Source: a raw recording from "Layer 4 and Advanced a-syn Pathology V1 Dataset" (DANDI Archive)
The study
Alpha-synuclein preformed fibrils (PFFs), which seed Lewy-like aggregates, were injected into mouse primary visual cortex (V1). Neuronal calcium was then imaged in vivo, in layer 4 at 3-6 months after injection and, in another mouse line, at a more advanced stage.

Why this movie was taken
It is one recording of many, collected to follow V1 activity after injection; it was not chosen for what it shows and may be uneventful. Live Scnn1a-Cre:GCaMP8s mouse 1844, 6 months after injection; whether it received fibrils or was a control is not stated. Two-photon imaging of GCaMP8s, targeted mainly to layer 4 excitatory neurons; it brightens when they fire and does not label aggregates. The run is labelled DG, read as drifting gratings; stimulus times are not stored. Left: fluorescence. Right: dF/F in the same field against each pixel's 30th percentile, 0% black to +74% white; speckle is noise, embossed edges are tissue motion. Imaged at 10 Hz, four raw frames averaged per movie frame (0.4 s); 150 frames, 0-59.6 s, excerpted from a longer run. Frames were rigidly aligned and smoothed; bleaching uncorrected. Spatial scale not recorded.

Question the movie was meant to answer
During a visual stimulation run, which labelled cells, if any, change fluorescence, when, and how are any changes distributed across the field and time?

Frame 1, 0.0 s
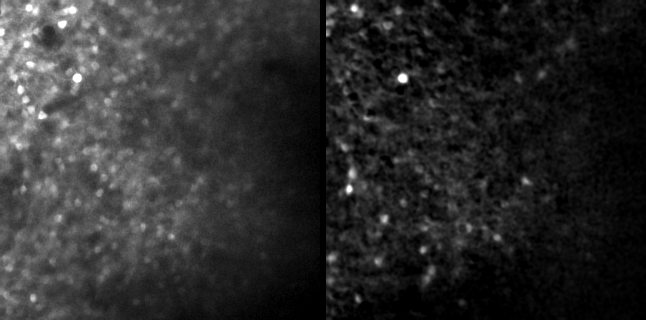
Layer 4 excitatory neurons of mouse V1, the main cortical target of visual input from the thalamus, are already firing sparsely as the clip opens. In these cells, spikes open voltage-gated calcium channels. Calcium then binds GCaMP8s, which brightens quickly but dims more slowly, so each soma reports its recent spiking. In mouse V1 generally, many of these neurons prefer particular grating orientations, and neighbours often differ in preference. A drifting grating should therefore recruit a scattered subset rather than a patch. The run will show which cells respond and whether they do so together. In other work, seeded alpha-synuclein has altered cortical excitability, but this mouse's treatment is unknown and aggregates are unlabelled.

At this moment a dozen or so compact, soma-sized spots stand above their own baselines, the strongest being one isolated cell and one of a close pair, while most labelled neurons stay near rest. The isolated cell is bright in raw fluorescence too, but many other bright somata show little dF/F, so brightness alone partly reflects expression or resting calcium. Dark gaps among the somata are probably blood vessels. Labelling fades across the field, probably from optics, depth or uneven expression, so silence on the dim side is weak evidence of inactivity.

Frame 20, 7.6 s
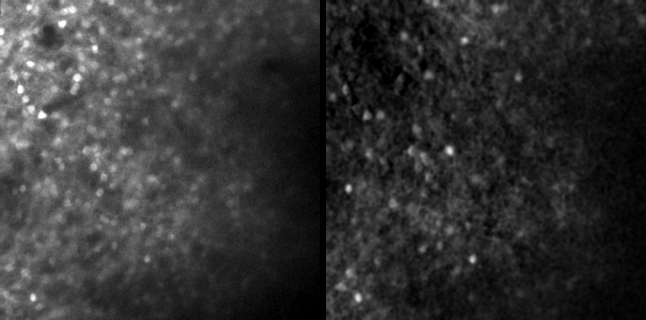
Layer 4 activity passes from one small set of neurons to another, on top of a field-wide signal that rises and falls repeatedly. The isolated cell, brightest at the start, fades over about 4 s, as expected when firing slows or stops and calcium is cleared; a soma next to it lights by 0.8 s and then fades too. At 3.6-4.0 s several scattered somata light up almost together, including one beside the vessel and one in the lower field that then dims gradually. A central cell joins at 5.6 s, and the strong member of the close pair fades and then brightens again by 5.2 s, so it probably fired a second time.

The diffuse signal between somata is low at 1.2 and 2.4 s with a brief rise between them, high at 3.6-4.4 and 5.2-5.6 s, low at 6.0-6.4 s and high again by 7.6 s. This is probably pooled calcium in dendrites, axons and out-of-focus cells, driven by a grating or by arousal. Tissue motion may contribute, especially near the large vessel at 7.6 s. Without stimulus times, the cell responses cannot be assigned to particular gratings.

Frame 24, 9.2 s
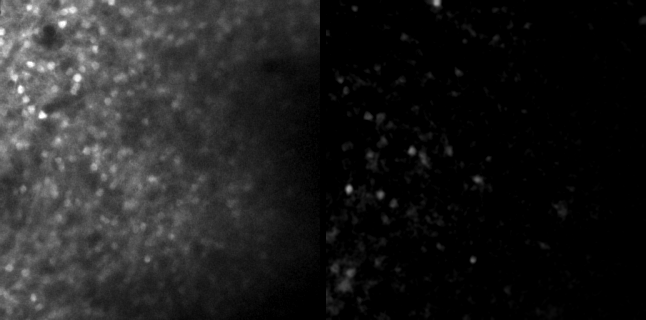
Layer 4 hands activity to a new set of neurons just before the field-wide signal collapses. A central cell bright at 7.6 s dims by 8.4 s, while a nearby soma and its elongated neighbour rise at 8.0 s. At 8.4 s several more join: a soma on the labelled side, one farther out with a diffuse halo, and one at the field edge. Opposite changes in close neighbours argue against a purely shared cause such as arousal or motion, and would fit mixed orientation tuning, though a grating change cannot be confirmed.

The diffuse signal peaks near 8.0 s and is almost gone by 9.2 s, even on the dim side. Pooled input and local firing probably fell together, but a shift in focus or a loss of stray light could also contribute. Because this background overlaps the somata, their dimming after 8.4 s is partly shared. The edge cell and one persistently bright soma still stand out, consistent with continued firing or calcium not yet cleared.

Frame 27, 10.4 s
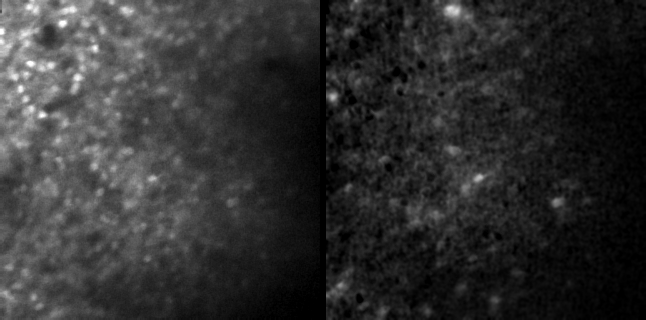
Two layer 4 neurons probably fire again or keep firing while tissue movement obscures much of the population. One central soma stays visible through the dim phase, strengthens by 10.0 s and is still bright at 10.4 s. On the weakly labelled side, a patch that was faint at 9.2 s becomes a distinct bright soma at 10.4 s, in raw fluorescence too, which favours a real calcium rise. Several somata active at 9.2 s have faded, as expected if their spiking stopped, although displacement could hide them.

The diffuse signal returns from 9.6 s and spreads across the field by 10.4 s. Renewed network activity could contribute, but somata smear at 10.4 s and dark holes open among the brightly labelled cells, which suggests that they moved sideways or out of focus. Movement therefore makes the earlier background collapse weaker evidence for a shared drop in firing. The enlarged signal near the field edge is similarly ambiguous. Movement often accompanies locomotion or arousal in mice, but neither was measured here.

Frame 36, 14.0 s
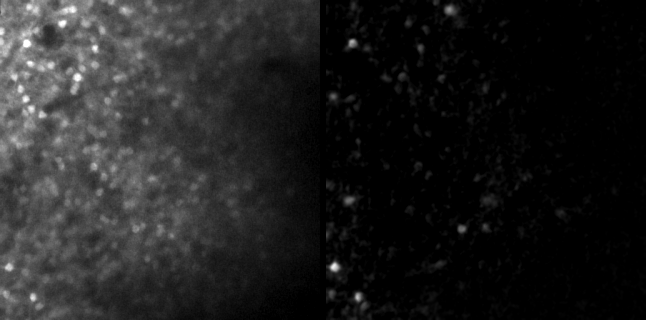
Layer 4 firing has moved to a new sparse set of neurons, and the two cells lit at 10.4 s in the centre and on the weakly labelled side have faded by 11.2 s. A soma beside the persistently active edge cell rises at 11.6-12.0 s, then dims and is lost by 14.0 s, a plausible brief burst followed by calcium clearance. Its neighbour dims more slowly, so the two do not share one time course. At 13.6 s two other cells on the labelled side begin to stand out. By 14.0 s they are bright in raw fluorescence too, along with a third near the lower edge, so spiking is the likely cause.

The diffuse signal falls by 11.2 s, returns weakly and vanishes between 13.6 and 14.0 s, just as somata sharpen and these cells brighten. This vanishing is a crossing of baseline: field-wide fluorescence drops only about 7%. The drop is larger in brightly labelled tissue, so uniform stray light explains little of it. Falling network activity could account for it, but the sharpening suggests that refocusing contributes.

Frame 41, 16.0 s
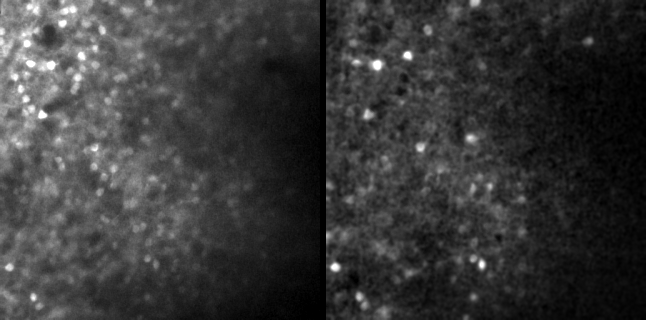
Layer 4 recruits another scattered set of neurons, this time while the diffuse signal builds and the somata stay sharp and in place. A lower-field soma lights first, at 14.4 s, and stays bright. One strongly labelled cell jumps at 15.2 s; by 15.6 s a near neighbour, a cell beside a vessel and a more central cell are bright, and another central soma joins at 16.0 s. GCaMP8s rises quickly, so these staggered onsets probably reflect different spike times. Layer 4 cells often prefer a particular grating phase, which could contribute, but spontaneous firing is also possible. Several cells active at 14.0 s fade, while the lower edge cell persists.

The diffuse rise begins as a central patch at 14.4 s and spreads across the field from 15.2 s. With little visible movement, pooled dendritic and axonal activity is a stronger explanation than before. Its reach into the dim side at 16.0 s still allows an out-of-focus or stray-light contribution.

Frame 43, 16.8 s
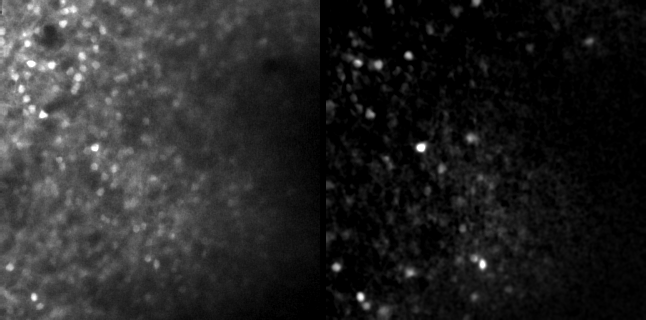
One central layer 4 neuron probably fires strongly as the rest of this active set winds down. Only moderately bright at 16.0 s, it jumps by 16.4 s and stays bright at 16.8 s, in raw fluorescence too. It climbs as the surrounding signal falls, so local spiking explains its rise better than a shared background. The strongly labelled cell, its near neighbour and the more central cell dim instead, consistent with slowed firing and calcium clearance. The lower-field soma remains bright, while a cell near the lower edge strengthens as the edge cell above it fades, again showing separate time courses.

The diffuse signal thins at 16.4 s and mostly disappears by 16.8 s, leaving a weak remnant around the central and lower cells. Somata do not sharpen from 16.4 to 16.8 s, so the many faint soma-shaped spots probably emerge because the haze around them has cleared. The fall is largest in brightly labelled tissue, which fits dendrites and axons losing calcium better than a uniform loss of stray light.

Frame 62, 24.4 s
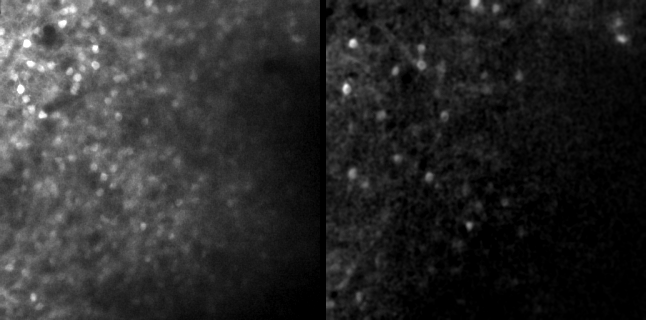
Layer 4 goes through its quietest stretch so far and then recruits a new scattered set of neurons. The central cell that jumped at 16.4 s decays by 19.2 s, as expected if its burst ended and calcium was cleared. Meanwhile a soma on the strongly labelled side jumps at 18.4 s, holds near its peak to 20.0 s and then fades. The cell beside the vessel brightens abruptly at 20.0 s, with fine branches around it that are gone by 20.4 s, probably its dendrites during a burst. These two are the clearest signals left at 20.4-22.0 s. Somata stay sharp and in place then, so movement is an unlikely cause of this lull. Falling network activity, perhaps between gratings, fits best, because the drop is greatest in brightly labelled tissue; stray light could explain only a minor part.

A lower-central neuron leads the recovery, bright at 23.2 s and dimmer by 24.4 s, as diffuse signal returns. By 24.4 s two strongly labelled cells, a top-edge cell and a pair in the weakly labelled corner are bright, with several weaker somata between them. The stronger recruitments so far, near 3.6, 7.6-8.4, 15.2-16.0 and 23.2 s, are spaced by about 4 s or its multiples, which hints at a regular stimulus, though spontaneous firing remains possible.

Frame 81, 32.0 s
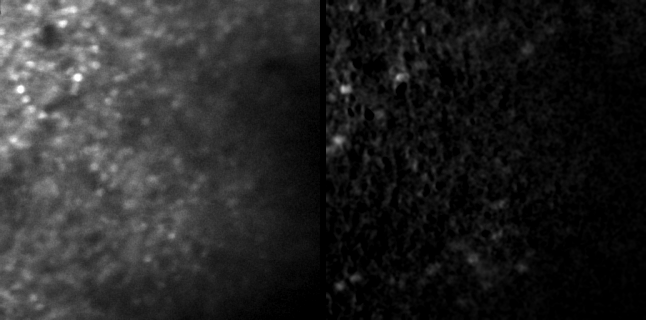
Layer 4 passes firing through two more scattered sets of neurons, then falls quiet except for one strongly labelled cell. The 24.4 s set has largely dimmed by 25.6 s. By 26.8 s a lower-central neuron and an adjacent pair near the lower edge are bright. At 28.0 s that neuron has faded and another close to it is lit, along with a cell beside the vessel and several on the labelled side. Such separate timing in neighbours again favours individual spiking over a shared signal.

The strongly labelled cell, modest at 26.8 s, is very bright from 27.2 s and stays so to 30.8 s, dimming only slowly while the diffuse signal vanishes. GCaMP8s usually dims faster than this after spiking ends, so the cell probably keeps firing. Somata stay sharp, making this a second lull that movement explains poorly; reduced network drive fits, though stray light remains possible. At 32.0 s, smeared somata and paired bright and dark edges indicate tissue displacement, so this cell's dimming and the apparent new signals are uncertain.

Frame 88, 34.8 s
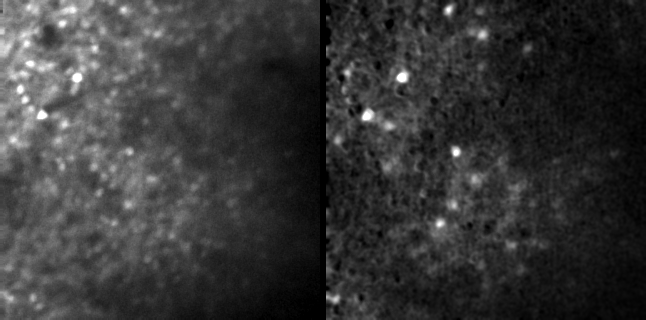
Layer 4 drops briefly to a few active neurons, then recruits a new scattered set within about a second. Two cells near the top edge light at 32.4 s. The stronger persists through the lull at 33.6 s and dims by 34.8 s, even though its surroundings brighten, so its firing probably slowed.

The isolated cell that was brightest at 0.0 s weakens at 33.6 s, recovers from 34.0 s and is very bright by 34.8 s, so the same neuron has probably been driven again. At 34.4 s the cell beside the vessel, which fired at 20.0 s, jumps and a central neuron lights. By 34.8 s both stand out in raw fluorescence, and several lower-central somata have joined. These staggered onsets would fit a new grating or spontaneous activity.

The diffuse signal vanishes while somata are sharp, then returns as they blur and dark holes open among the labelled cells. Pooled activity may contribute, but movement or refocusing makes this swing weaker evidence for shared firing than the individual somatic rises.

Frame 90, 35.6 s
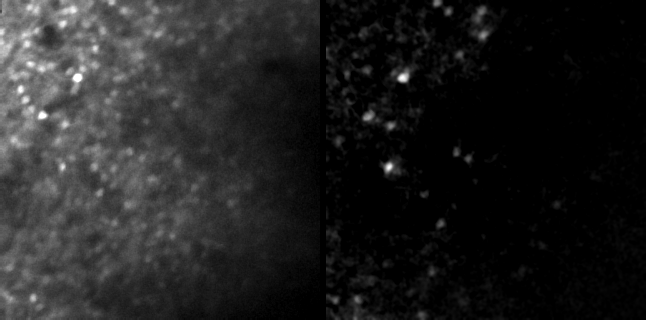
One layer 4 neuron on the labelled side probably fires a burst as the 34.8 s set winds down. It is only faintly raised through 35.2 s, then jumps by 35.6 s, in raw fluorescence too, while its surroundings darken. Shared background cannot produce that opposite change, so local spiking is the best explanation. Its soft halo could be its own dendrites or out-of-focus light.

The central neuron dims sharply by 35.2 s, while a soma touching its flank emerges and remains weakly visible. The vessel-side cell and the lower-central somata also lose signal, consistent with slowed firing and calcium clearance, though part of their loss is shared with the background. The isolated cell stays bright, so it probably keeps firing.

The diffuse signal falls in two steps and is almost gone by 35.6 s, even on the dim side, a total drop of about 14%. Most of that drop scales with labelling brightness, as expected if dendrites and axons lose calcium. Somata are scarcely sharper at 35.6 s than at 34.8 s, so refocusing explains little of it; a minor part could be stray light.

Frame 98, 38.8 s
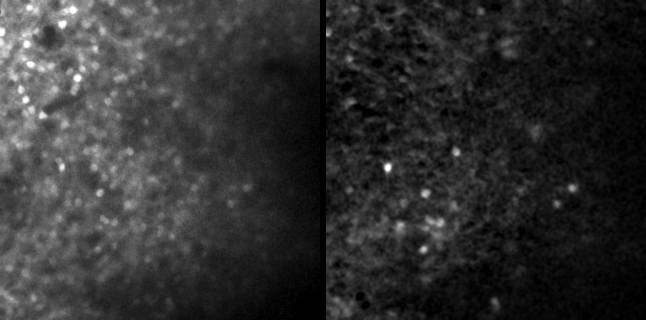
One labelled-side layer 4 neuron keeps firing for about 3 s while a new set joins in stages. The cell that jumped at 35.6 s stays bright to 38.8 s, brightest near 37.2-37.6 s, so repeated spiking explains it better than the single burst suggested earlier. Its halo fades by 36.8 s while the soma stays bright, so the halo was probably not just this soma's own light and may have included nearby or out-of-focus processes.

A central neuron climbs gradually to a peak at 38.0 s, and a lower-central soma also rises. By contrast, the isolated cell dims sharply between 36.4 and 36.8 s, as expected if its long firing slowed. At 38.0 s two neighbours on the weakly labelled side light up together, and an adjacent lower-central pair emerges while somata remain sharp, favouring spiking. The near-coincident onset would fit a shared visual drive, though spontaneous firing remains possible.

The diffuse signal rises briefly at 36.4 s and again at 38.0 s, dips at 38.4 s and returns at 38.8 s, when dark holes among labelled cells point to movement as a contributor.

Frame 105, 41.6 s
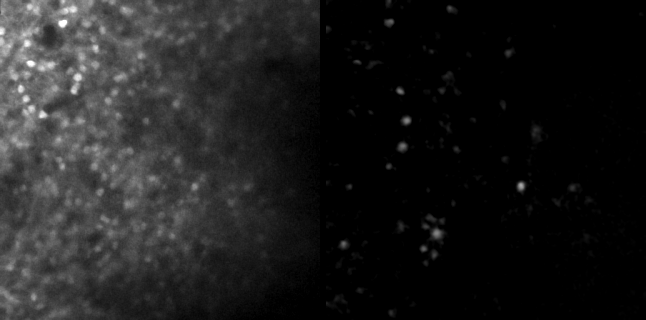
Layer 4 hands firing from the long-active labelled-side neuron to a new set, which includes a local cluster as well as scattered cells. That neuron fades between 39.2 and 40.0 s, as expected when spiking slows and calcium is cleared, and the central plateau cell dims too. A cell toward the weakly labelled side appears at 39.2 s and stays very bright from 39.6 to 40.8 s, in raw fluorescence too, so it probably fires repeatedly.

The lower-central pair grows into a tight group by 39.6-40.0 s, then one member dominates by 40.8 s. Nearby neurons may share input, though overlapping processes could add to their signals. Three labelled-side somata brighten between 40.0 and 40.8 s. Movement may enhance them at 40.8 s, but they remain distinct afterwards, favouring spiking.

The diffuse signal, strongest in an upper-central patch at 39.6 s, vanishes by 41.6 s. Falling network activity or lost stray light could explain this, so the dimming shared by the surviving somata need not mean they all stopped firing.

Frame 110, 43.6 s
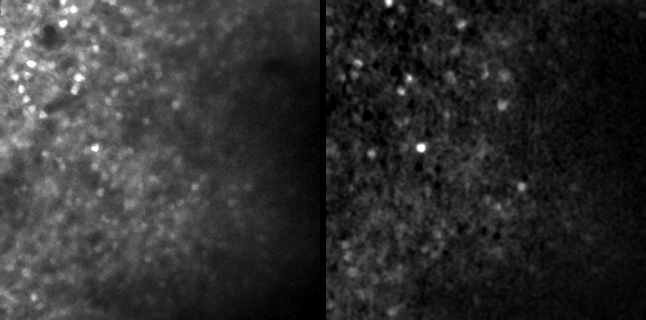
One layer 4 neuron on the labelled side probably fires a strong burst or sustained train as the earlier local cluster winds down. Its soma emerges at 42.4 s and is very bright from 42.8 to 43.6 s, in raw fluorescence too. It is the same neuron that fired strongly at 16.4 s, so it has been driven twice within the clip. A close neighbour that was already active fades over the same period, so shared background or movement cannot explain both.

The lower-central cluster stays visible through 42.4 s, supporting the earlier caution that it had not simply stopped firing when the background vanished. It then fades by 43.6 s even as diffuse signal surrounds it, so slowed spiking and calcium clearance are now the likelier cause. The cell toward the weakly labelled side dims only slowly, and a small group near it appears at 42.8-43.2 s before weakening.

A top-edge cell brightens by 42.4 s and persists. By 43.6 s scattered others have joined, including a pair near the vessel. The diffuse signal returns from 42.0 s with somata mostly in place, so pooled activity is plausible, though small dark holes leave room for slight movement.

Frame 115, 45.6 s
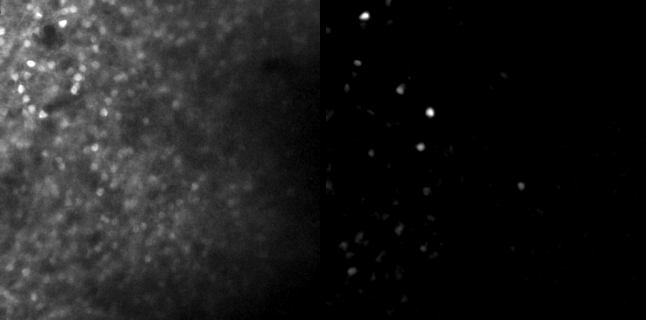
Two layer 4 neurons on the labelled side begin to fire just as the 43.6 s set winds down. One near the top edge is already bright at 44.8 s, when one below the vessel-side pair is still climbing, and both are the brightest signals by 45.6 s. They climb while the background falls, and the lower one also stands out in raw fluorescence, so local spiking is the best explanation.

The neuron that was very bright at 43.6 s dims from 44.0 to 44.8 s, as expected when a burst ends and calcium is cleared. It then holds a modest level despite the falling background, so some firing probably continues. One vessel-side cell fades quickly while its partner persists, again showing separate time courses. A labelled-side soma, a weakly labelled-side cell and several lower-field somata peak near 44.4 s, then decline.

The diffuse signal lingers longest in the lower field and drops below baseline by 45.6 s, even on the dim side. Somata are about equally sharp throughout, and the loss is larger in brightly labelled tissue, so falling network activity is the likeliest cause, with stray light at most a minor part.

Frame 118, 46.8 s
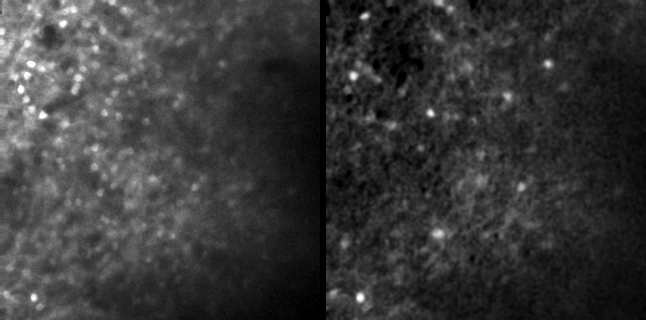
Layer 4 recruits a new scattered set of neurons as a brief lull ends with a tissue jolt. At 46.0 s the population is nearly silent and somata are sharp. The two cells that led at 45.6 s are dimming, as is the vessel-side partner. The two leaders fade in step, from nearly 80% above baseline at 45.6 s to 60% at 46.0 s, and both are still raised by about half at 46.8 s, so calcium is slow to clear or some firing continues.

At 46.4 s somata smear sideways, yet a cell on the weakly labelled side and one near the lower edge are already emerging. By 46.8 s both are bright, the lower-edge cell strikingly so in raw fluorescence, and a strongly labelled cell, a lower-central cell and another on the weakly labelled side have joined. Their compact shape after the smear eases favours spiking, perhaps to a new grating or with arousal.

The diffuse signal returns with the jolt and strengthens by 46.8 s, showing fine thread-like texture in the lower centre that could be active dendrites or axons. Dark holes near the vessel show that displacement persists, so movement probably contributes.

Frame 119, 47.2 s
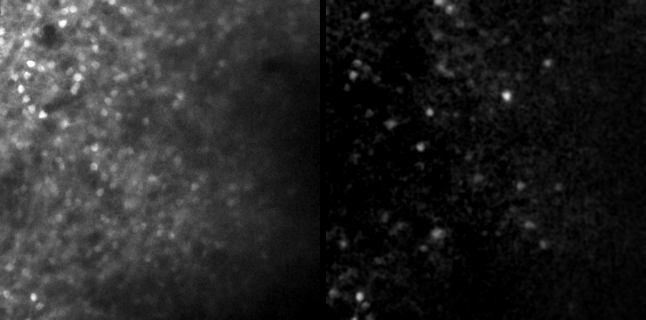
One layer 4 neuron probably keeps firing or fires again while the field-wide signal falls back in 0.4 s. Lying toward the weakly labelled side, it goes from modest to the brightest signal in the field. It rises as its surroundings darken, so local spiking explains it better than shared background. The central soma that fired at 43.6 s also becomes distinct, but it gains little over its own surroundings, so it may be unmasked rather than newly active.

The lower-edge, lower-central and strongly labelled cells recruited by 46.8 s dim but remain visible. That they outlast the jolt supports real calcium rises. Because the background falls with them, their dimming need not mean that all have stopped firing. A few fainter somata also become distinct on the weakly labelled side, perhaps for the same unmasking reason.

The thread-like texture disappears almost completely with the diffuse signal. Dendrites or axons may have lost calcium, since most of the loss scales with labelling brightness. About a third is uniform and the dim side swings most, so stray or out-of-focus light probably contributes. Somata had already regained their sharpness by 46.8 s, so refocusing explains little.

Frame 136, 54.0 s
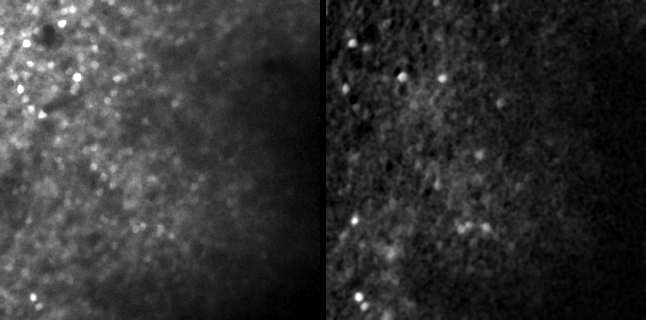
Layer 4 fires sparsely, sinks into another deep lull, then recruits a new scattered set that stays active for about 2-3 s. As the cell that led at 47.2 s fades, a strongly labelled neuron lights at 48.0-48.4 s. At 49.2 s a lower-central neuron jumps, with a short process beside its soma, during a brief rise in diffuse signal. By 49.6 s only a few somata remain above baseline. Somata stay sharp and the drop scales with labelling brightness, so reduced drive fits better than movement or stray light.

From 50.0 s a strongly labelled neuron near the field edge, the one that fired from 27.2 to 30.8 s, is bright against an otherwise dark background, and a top-edge cell joins by 50.4 s, so both are probably spiking. Short threads beside the edge neuron could be its proximal dendrites. By 51.6 s a vessel-side cell, a close neighbour, a central cell and a lower-field cell have joined. They persist at 52.8 s as the diffuse signal falls, favouring continued firing over shared background.

The lower-edge cell, nearly dark at 50.4 s, brightens again with its neighbour, suggesting renewed spiking. A lower-central row emerges at 52.8 s and strengthens by 54.0 s, perhaps through shared input. Dark holes at 54.0 s suggest that movement contributes to the returning diffuse signal.

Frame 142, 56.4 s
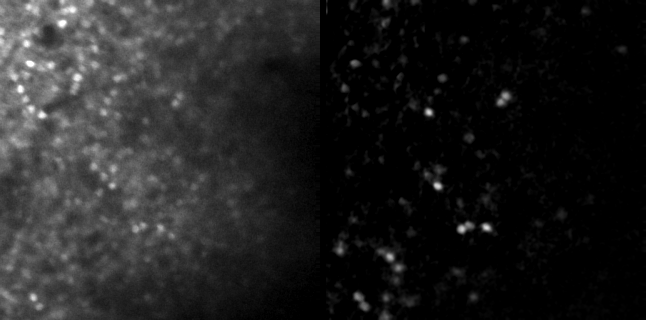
Layer 4 recruits a new set of neurons within about 0.8 s, the largest so far, and their signals last through most of the interval. The lower-central row strengthens from 54.4 s, supporting real spiking in those cells rather than a movement effect. A central soma joins at 54.4 s, and a cell above it, one of the two that led at 45.6 s, jumps at 54.8 s. Both stay bright to 56.0 s, so they probably keep firing. At 55.2 s about one in eight of the somata seen to be active during the clip is well above its baseline. Meanwhile the vessel-side cell and the labelled-side edge cells active at 54.0 s fade. This handover would fit a grating change, though spontaneous firing remains possible.

In a pair toward the weakly labelled side, one neuron leads and its partner catches up by 55.6-56.0 s, so close neighbours again differ in timing.

Fine branches above the row appear at 54.8 s and soon fade, probably active dendrites or axons within the diffuse signal. That signal wanes from 54.8 s, then vanishes between 56.0 and 56.4 s, just after tissue displacement. Refocusing or lost stray light may therefore account for part of the shared somatic dimming.

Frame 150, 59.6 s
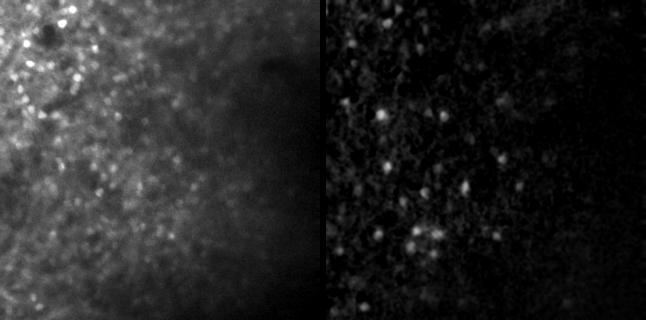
Layer 4 goes through one more near-silent lull, then recruits neurons in stages until the clip ends. At 56.8 s only the previous set remains above baseline. The central row then fades, while a soma at its end away from the labelled side, the cell that fired at 49.2 s, lights by 57.2 s and outlasts it, so its firing is not simply shared. A lower-field cell and a strongly labelled cell are clear from 57.6 s, hold to 58.4 s and dim by 59.6 s, consistent with slowed spiking and calcium clearance.

A lower-central group builds from 58.4 s and is clear by 59.2-59.6 s, perhaps through shared input. At 59.6 s several other somata brighten as the diffuse signal wanes, including the labelled-side cell that fired from 35.6 s, favouring local spiking, although the one near the vessel borders a dark hole and may be enhanced by displacement. Holes and streaks also make the diffuse peak at 58.4 s ambiguous.

Across the clip, sparse, changing subsets respond, sometimes in local groups. Somatic onsets bunch about every 4 s, in both halves of the clip, and the field-wide signal swings at the same rate, as regularly repeated gratings would produce. Without stimulus times, neither the tuning of any cell nor any effect of fibrils can be inferred.

